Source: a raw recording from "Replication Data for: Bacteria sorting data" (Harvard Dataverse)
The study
Group A Streptococcus is carried by flow through a deterministic lateral displacement (DLD) device, a microfluidic pillar array that sorts particles by effective size. The deposit holds the videos and images of bacteria inside device 1 and in batch.

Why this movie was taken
It is one of several short clips of passages along pillar rows; others show two outlets and an outlet reservoir. The authors cropped it to about two pillar rows and labelled it 'first Dc' (probably the section with the first critical diameter). Flow runs left to right. The large fixed circles are pillars; small moving objects are inferred to be bacteria or clusters. The species is non-motile, so movement is passive; viability is not recorded. Top: transmitted light, probably brightfield, 40X by file name. Bottom: the same frames, lightly smoothed, with static background and pillar vibration subtracted; mid-grey is no change, dark and bright are optical contrast, and faint pillar outlines are artefacts. 205 frames, every second frame of a 410-frame clip. Frame interval, scale, strain and flow rate are unknown. The source is JPEG-compressed. No stimulus is recorded.

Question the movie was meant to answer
What path do objects carried by the flow take relative to the pillar rows, and do their orientation or shape change on the way?

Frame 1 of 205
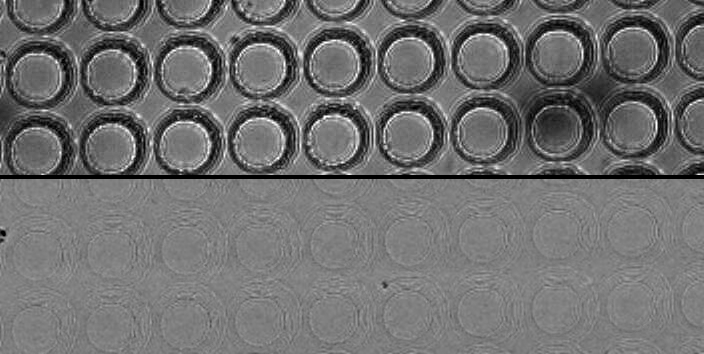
Group A Streptococcus (*S. pyogenes*) grows as non-motile cocci, each a little under a micrometre across. Streptococci divide in successive parallel planes (PMC5393624) and often stay joined through shared wall, so a suspension can hold single cells, pairs, chains and clumps. Here they are cargo: flow carries them left to right through pillar rows set at a slight tilt to the stream. In DLD devices generally, a particle whose effective size is below the critical diameter follows the fluid and zigzags between rows, while a larger one is pushed out of the thin stream beside each pillar and is bumped along the tilted row (PMC8951003). A chain complicates this, because its effective size depends on whether it lies along the flow, tumbles or bends. The clip asks which path each object takes and whether its orientation or shape changes on the way.

At the start the array carries very little. One compact, strongly contrasting object is entering at the upstream edge beside the upper full row, probably a chain or small cluster, though it is too cut off to tell. A much smaller speck sits in the lane between the two full rows, perhaps a single coccus, a pair or debris. A still fainter spot farther down that lane may be another small body out of focus. One frame cannot reveal any object's path or motion.

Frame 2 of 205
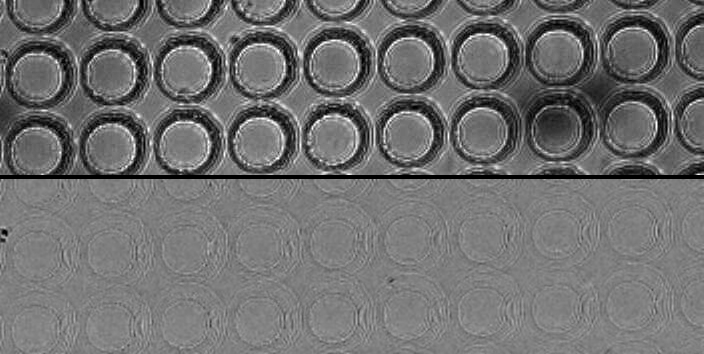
The flow is moving both objects passively, but not equally. The small speck has advanced roughly a tenth of a pillar spacing and shifted sideways, now rising over the upstream shoulder of a pillar in the lower full row. That is the course fluid takes as it is deflected around a post, so the speck is probably following a streamline. It cannot yet be assigned to zigzag or bump mode, which would show only over several pillars. Its weaker contrast may mean it has changed height relative to the focal plane, rather than that it has changed itself.

The larger object has moved less than half as far and remains at the upstream edge. It sits nearer the in-line gap between successive posts of the upper row, where flow is generally slower than in the open lane; drag near a wall could also hold it back. More of it is now in view and it looks lobed, consistent with several joined cocci, but rotation or bending cannot be judged yet.

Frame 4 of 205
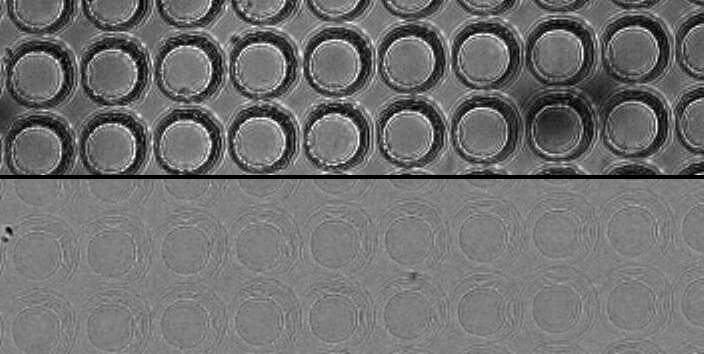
The flow is now squeezing the small speck through the throat between facing pillars of the two full rows. It travels about 0.3 of a pillar spacing, with the second step longer than the first. Liquid must speed up where the gap narrows, so this acceleration and the flattening of its sideways climb fit passive transport along a streamline. Its apparent shape is too faint against the residual pillar pattern to show rotation.

The larger object creeps forward at perhaps a fifth of that speed, edging up around the upstream shoulder of the first upper-row pillar. Flow is generally slow near a post's upstream face and wall, so hydrodynamic drag there probably explains the delay, though brief contact is possible. Now almost fully in view, it shows at least two lobes lying roughly along the pillar's curve, consistent with a short chain or small cluster of cocci. Because it was cut off before, that alignment cannot be called a rotation.

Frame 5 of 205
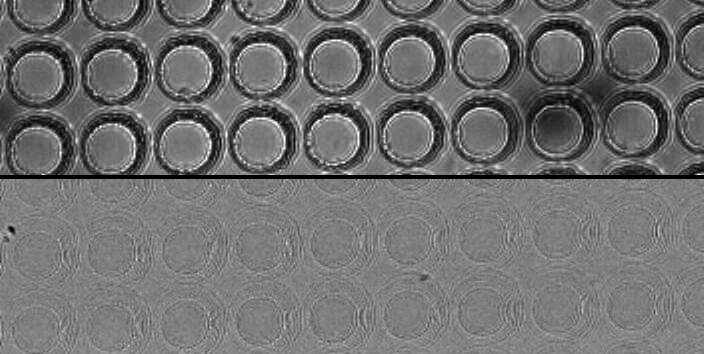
The flow has carried the small speck just past the narrowest point between the two full rows. It advances about 0.14 of a pillar spacing, and its sideways climb has turned into a slight descent behind the crest of the lower-row pillar. Fluid spreads back toward the centreline as a gap widens, so this reversal supports streamline following, but a single pillar still cannot separate zigzag from bump mode. The speck now looks slightly longer along the flow; it is too faint to tell whether a pair has turned or its contrast has merely changed.

The larger object keeps creeping around the upstream shoulder of its pillar at roughly a quarter of the speck's speed, so it is not firmly stuck. Its leading lobe stays strongly contrasted while the trailing lobe fades. A short chain tilting out of focus could do this, but the lobes could also be separate bodies travelling together, so the earlier reading of joined cocci remains provisional.

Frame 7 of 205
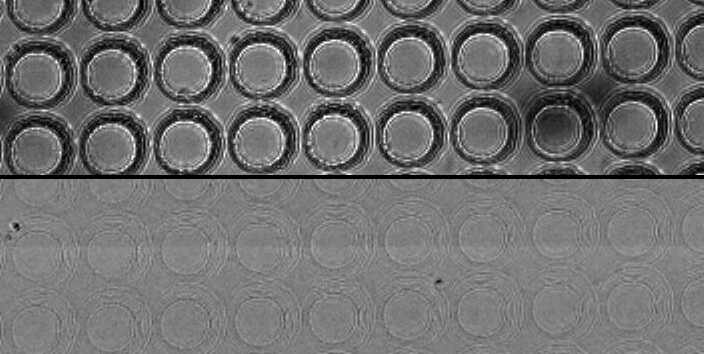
The flow is now releasing the small speck into the wider space behind the lower-row pillar, and the speck is slowing as it goes. It covers about 0.2 of a pillar spacing over two frames, against about 0.14 in the single frame before, and the second step is the shorter. It keeps descending along the pillar's downstream shoulder, as fluid leaving a throat would. This is a branch point: dropping between this post and the next would fit a zigzag step, while crossing above the next post would keep it in its lane. The speck looks darker and more compact again, so its earlier elongation was probably a focus or contrast effect.

The larger object still creeps around its pillar's upstream shoulder at roughly a third of the speck's speed, and it has begun to turn. The line through its lobes has swung by about 15 degrees since frame 4, the outer, darker end leading, as faster fluid on the open-lane side would turn it. The leading lobe also draws slightly ahead of the faint trailing one. A flexing chain, a tilt in height or two separate bodies could explain that widening.

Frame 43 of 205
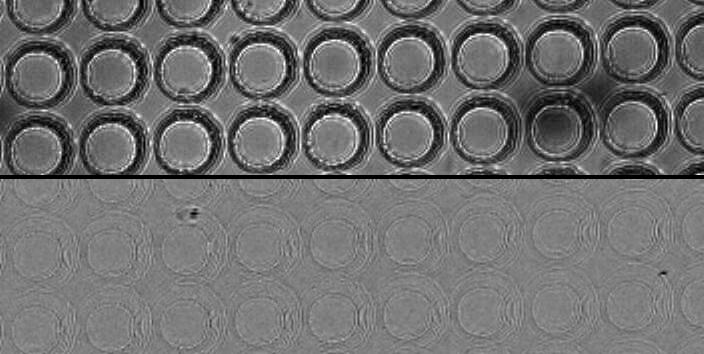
The flow has carried the larger object past two posts of the upper row to the crest of the third, on the same side of the row and at almost the same distance over each crest. This fits bump mode but does not prove it: the row climbs only about 4% of a spacing per post, so a zigzagging particle could pass some 24 posts before crossing, if the flow runs straight across the view.

The object tumbles end over end, half a turn per post. Its dark lobe leads over the first crest, trails over the second and leads over the third, the outer end always swinging downstream, probably pulled by faster fluid in the open lane. It is slow in the in-line gaps and fast in the throats. The lobes stay together through this whole turn, which favours a linked chain or cluster.

The small speck, continuously traceable, is three posts on at nearly its earlier distance from the lower row, so it did not drop through at the branch point. A fainter, faster speck farther out in the larger object's lane loses about 3% of a spacing to the upper row at each post, as fluid drifting toward a tilted row would carry it.

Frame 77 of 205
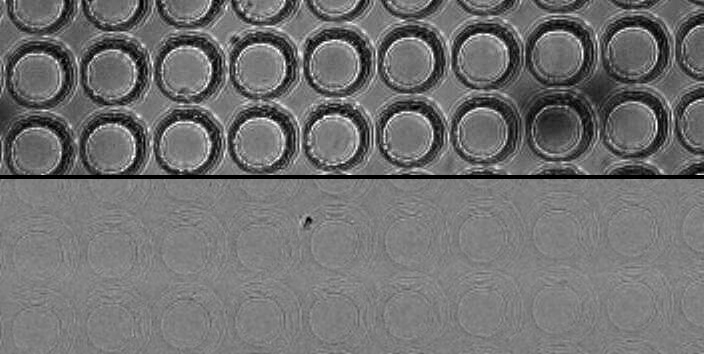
The larger object is lingering in the slow fluid of an in-line gap, between the fourth and fifth posts of the upper row. It has advanced about 1.6 pillar spacings since the last note, but over the final six frames it creeps only about 0.01 of a spacing per frame, several-fold below its average. It has dipped about 0.04 of a spacing nearer the row than in the previous gaps, deeper into the slow fluid near the posts, then edges up the fifth post's upstream shoulder instead of slipping through. Brief wall contact is possible. No other particle is in view from about frame 67, so a pause in the flow cannot be excluded.

The half-turns continue: the dark lobe trails over the fourth crest, then becomes the outer end in the gap, standing nearly across the flow. Turning slows with travel, to about 2 degrees per frame from about 10. The object again looks shorter in the gap than at a crest, so it shortens and lengthens with each post, by bending or by tipping out of the focal plane.

The small speck has left downstream. The faint outer speck also leaves, having lost about 0.15 of a spacing to the upper row over six posts, which the larger object has not.

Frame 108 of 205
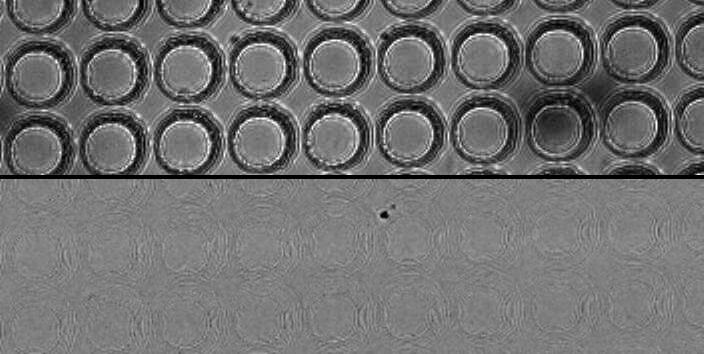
The flow has freed the larger object from the gap and carried it past the fifth post to the upstream shoulder of the sixth, still on the same side of the upper row. It needed about 34 frames from the fourth crest to the fifth, against 15 to 16 for each earlier post, and it crossed the fifth crest at little more than half its usual crest speed. Its distance over that crest was unchanged. Having climbed with the tilted row instead of slipping through another gap, it adds to the case for bump mode. Slower flow, or a height nearer floor or ceiling, could explain the slow crossing.

The object completes another half-turn: the dark end leads over the fifth crest and trails at the sixth post. Every frame shows its outer end swinging downstream, so this is a real flip rather than lobes swapping contrast. Over the last three frames the lobes draw apart and the outer one fades, as on approach to earlier crests. A bent chain opening, or a link out of focus, could explain this; separate bodies are less likely after so many matched turns.

A faint new speck, a coccus or debris, enters the lane between the full rows near frame 90 and follows the lower row.

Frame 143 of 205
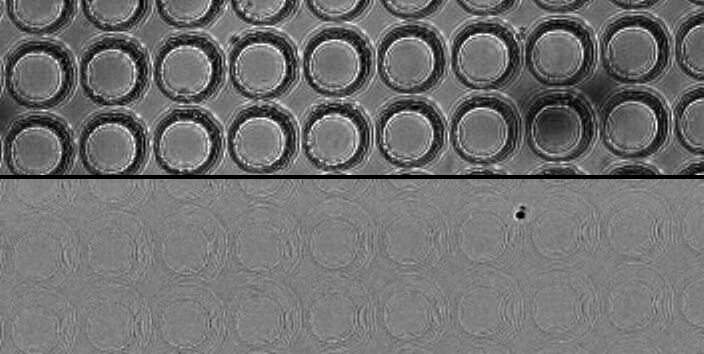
The flow has carried the larger object past the sixth and seventh posts, and it is again lingering in the slow fluid of the in-line gap, on the same side of the upper row. It advances about 1.8 spacings, then slows to half or less of its average speed, dipping toward the row before levelling off. Its distance over the sixth and seventh crests matches the earlier ones, so seven posts without losing ground to the row add to the case for bump mode, although this gap is not yet cleared.

The half-turn per post continues: the dark lobe trails over the sixth crest and leads over the seventh. The pair then turns by roughly a right angle in the last six frames, its faint lobe swinging over the open-lane side and ending tilted slightly downstream. Faster fluid on that side would turn it this way.

The lobes sit closer here than over the two crests, as in every gap so far. A cycle tied to the posts favours a linked, perhaps flexible chain or cluster, bent or foreshortened when across the flow and drawn out along it in the throat; tilt out of focus could also contribute.

The faint speck keeps pace along the lower row at a steady distance.

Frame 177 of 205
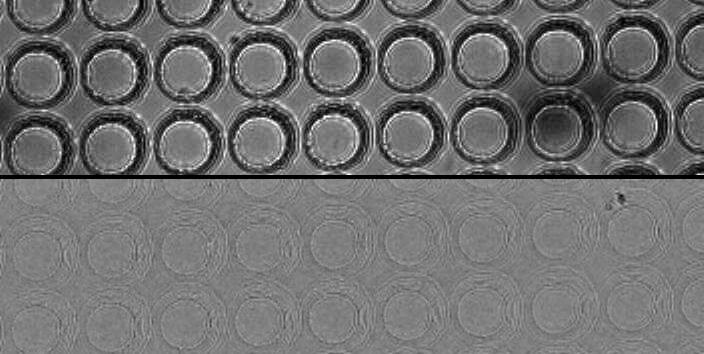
The flow has carried the larger object past the eighth post to the upstream shoulder of the ninth, so it cleared the gap where it was lingering without crossing the row. Its distance over the eighth crest equals that over the earlier ones, so eight posts passed without losing ground strengthen the case for bump mode; the short view relative to the tilt still prevents proof.

The tumbling has advanced by another half-turn: the dark lobe trails over the eighth crest and leads again here. The lobes now sit about twice as far apart as in the gap before the eighth post, repeating the widening seen on each approach to a crest. Over the last six frames their spacing barely changes while the pair turns about 10 to 15 degrees toward the flow, outer end leading. Turning as a unit favours a short chain or cluster with a poorly visible link, rotated by faster fluid on the open-lane side.

Both lobes fade, and the leading one shows a small bump at its outer edge. The same fading and banding accompany the approach to each throat, so light bent by the nearby posts, or a change of height, explains them better than another coccus coming into view.

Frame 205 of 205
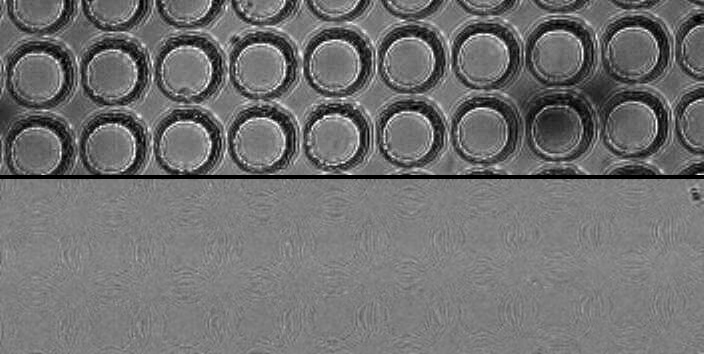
The flow has carried the larger object past the ninth post to the upstream shoulder of the tenth, still on the same side of the upper row. It crept through the last in-line gap, then roughly doubled its speed over the final six frames as it climbed toward the throat. Over all nine crests its distance from the post varied by only about 0.03 of a spacing, whereas the faint speck that crossed the same lane earlier lost about 0.02 at every post. That contrast strongly favours bump mode, though a crossing beyond the view is not excluded.

The dark lobe leads over the ninth crest and now trails: another half-turn, traced through the gap. The lobes' spacing is about the same as before the flip, which favours a linked chain or cluster. In the gap, near frame 188, the dark lobe shows two bodies side by side with the faint lobe beyond, so it probably holds at least two cocci. The bands stacked across it in the last frame recur near every throat and are probably optical.

The faint speck beside the lower row has now ridden that row for about seven posts without drifting toward it, so small apparent size alone does not mark a zigzag path here.

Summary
Flow carries non-motile Group A Streptococcus passively through tilted pillar rows, where an object's effective size should decide whether it crosses a row or is bumped along it. One larger, lobed object, probably a short chain or cluster, enters at frame 1. It reaches the third post of the upper row by frame 43, the gap between the fourth and fifth at frame 77, the sixth at 108, the gap after the seventh at 143, the ninth at 177 and the tenth at 205, always on the same side. It tumbles end over end, half a turn per post, its outer end always swinging downstream, so its dark lobe leads over the odd-numbered crests and trails over the even ones. It slows in every in-line gap and speeds up in every throat. Each of the first three post-to-post steps takes 15 to 16 frames, the step from fourth to fifth crest 34, and later ones 20 to 24. A small speck travels faster, keeps to its lane for four posts and leaves near frame 49. A fainter one crosses the larger object's lane (about frames 12 to 66), and another rides the lower row from about frame 90 to the end.

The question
Largely answered for the larger object. It follows the upper row past nine posts without crossing, and its distance over each crest varies by only about 0.03 of a spacing. The faint speck farther out in the same lane loses about 0.02 of a spacing to that row at each post, as fluid flowing at an angle to the row would. This contrast strongly favours bump mode, in keeping with the authors' label 'displaced'. The row climbs about one row spacing in 24 posts. A published estimate for such arrays (PMC13118485) would then put the critical diameter near 0.3 of the gap between posts, if the flow runs straight across the view. A crossing beyond the view remains possible. Two small specks hold their distance from the lower row over four and seven posts, so their mode stays open. Orientation clearly changes, by half a turn per post. Apparent length also cycles, shortest in the gaps and longest near the crests, but bending, tilt and focus cannot be separated.

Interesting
1. The larger object nearly stops between the fourth and fifth posts (frames 67 to 88), where it also dips nearer the row and almost stops turning. Four objects in three sister clips slow in the gaps too, but none stalls like this. The stall is certain; its cause is not. Near-wall drag, brief surface contact or a pause in the flow could each do it, since no other particle was in view. Matched beads, tracers in the same field, and strains differing in surface adhesins would separate drag from adhesion.

2. The lobes draw together in the gaps and apart near the crests, yet keep turning as a unit for nine posts. This is probably a linked chain or cluster with a poorly visible link, perhaps held by unsplit septal wall. Confidence is fairly high for a linked object, low for bending. Fast imaging at several heights with a fluorescent cell-wall stain would show the link.

3. One lobe is darker throughout, and in a gap near frame 188 it shows two bodies side by side. The ends may hold different numbers of cocci, or differ in height or condition. The stacked bands near each throat, including frame 205, are probably optical. Confidence is low. Membrane and viability stains with three-dimensional tracking would distinguish these, and show whether unequal ends alter tumbling.

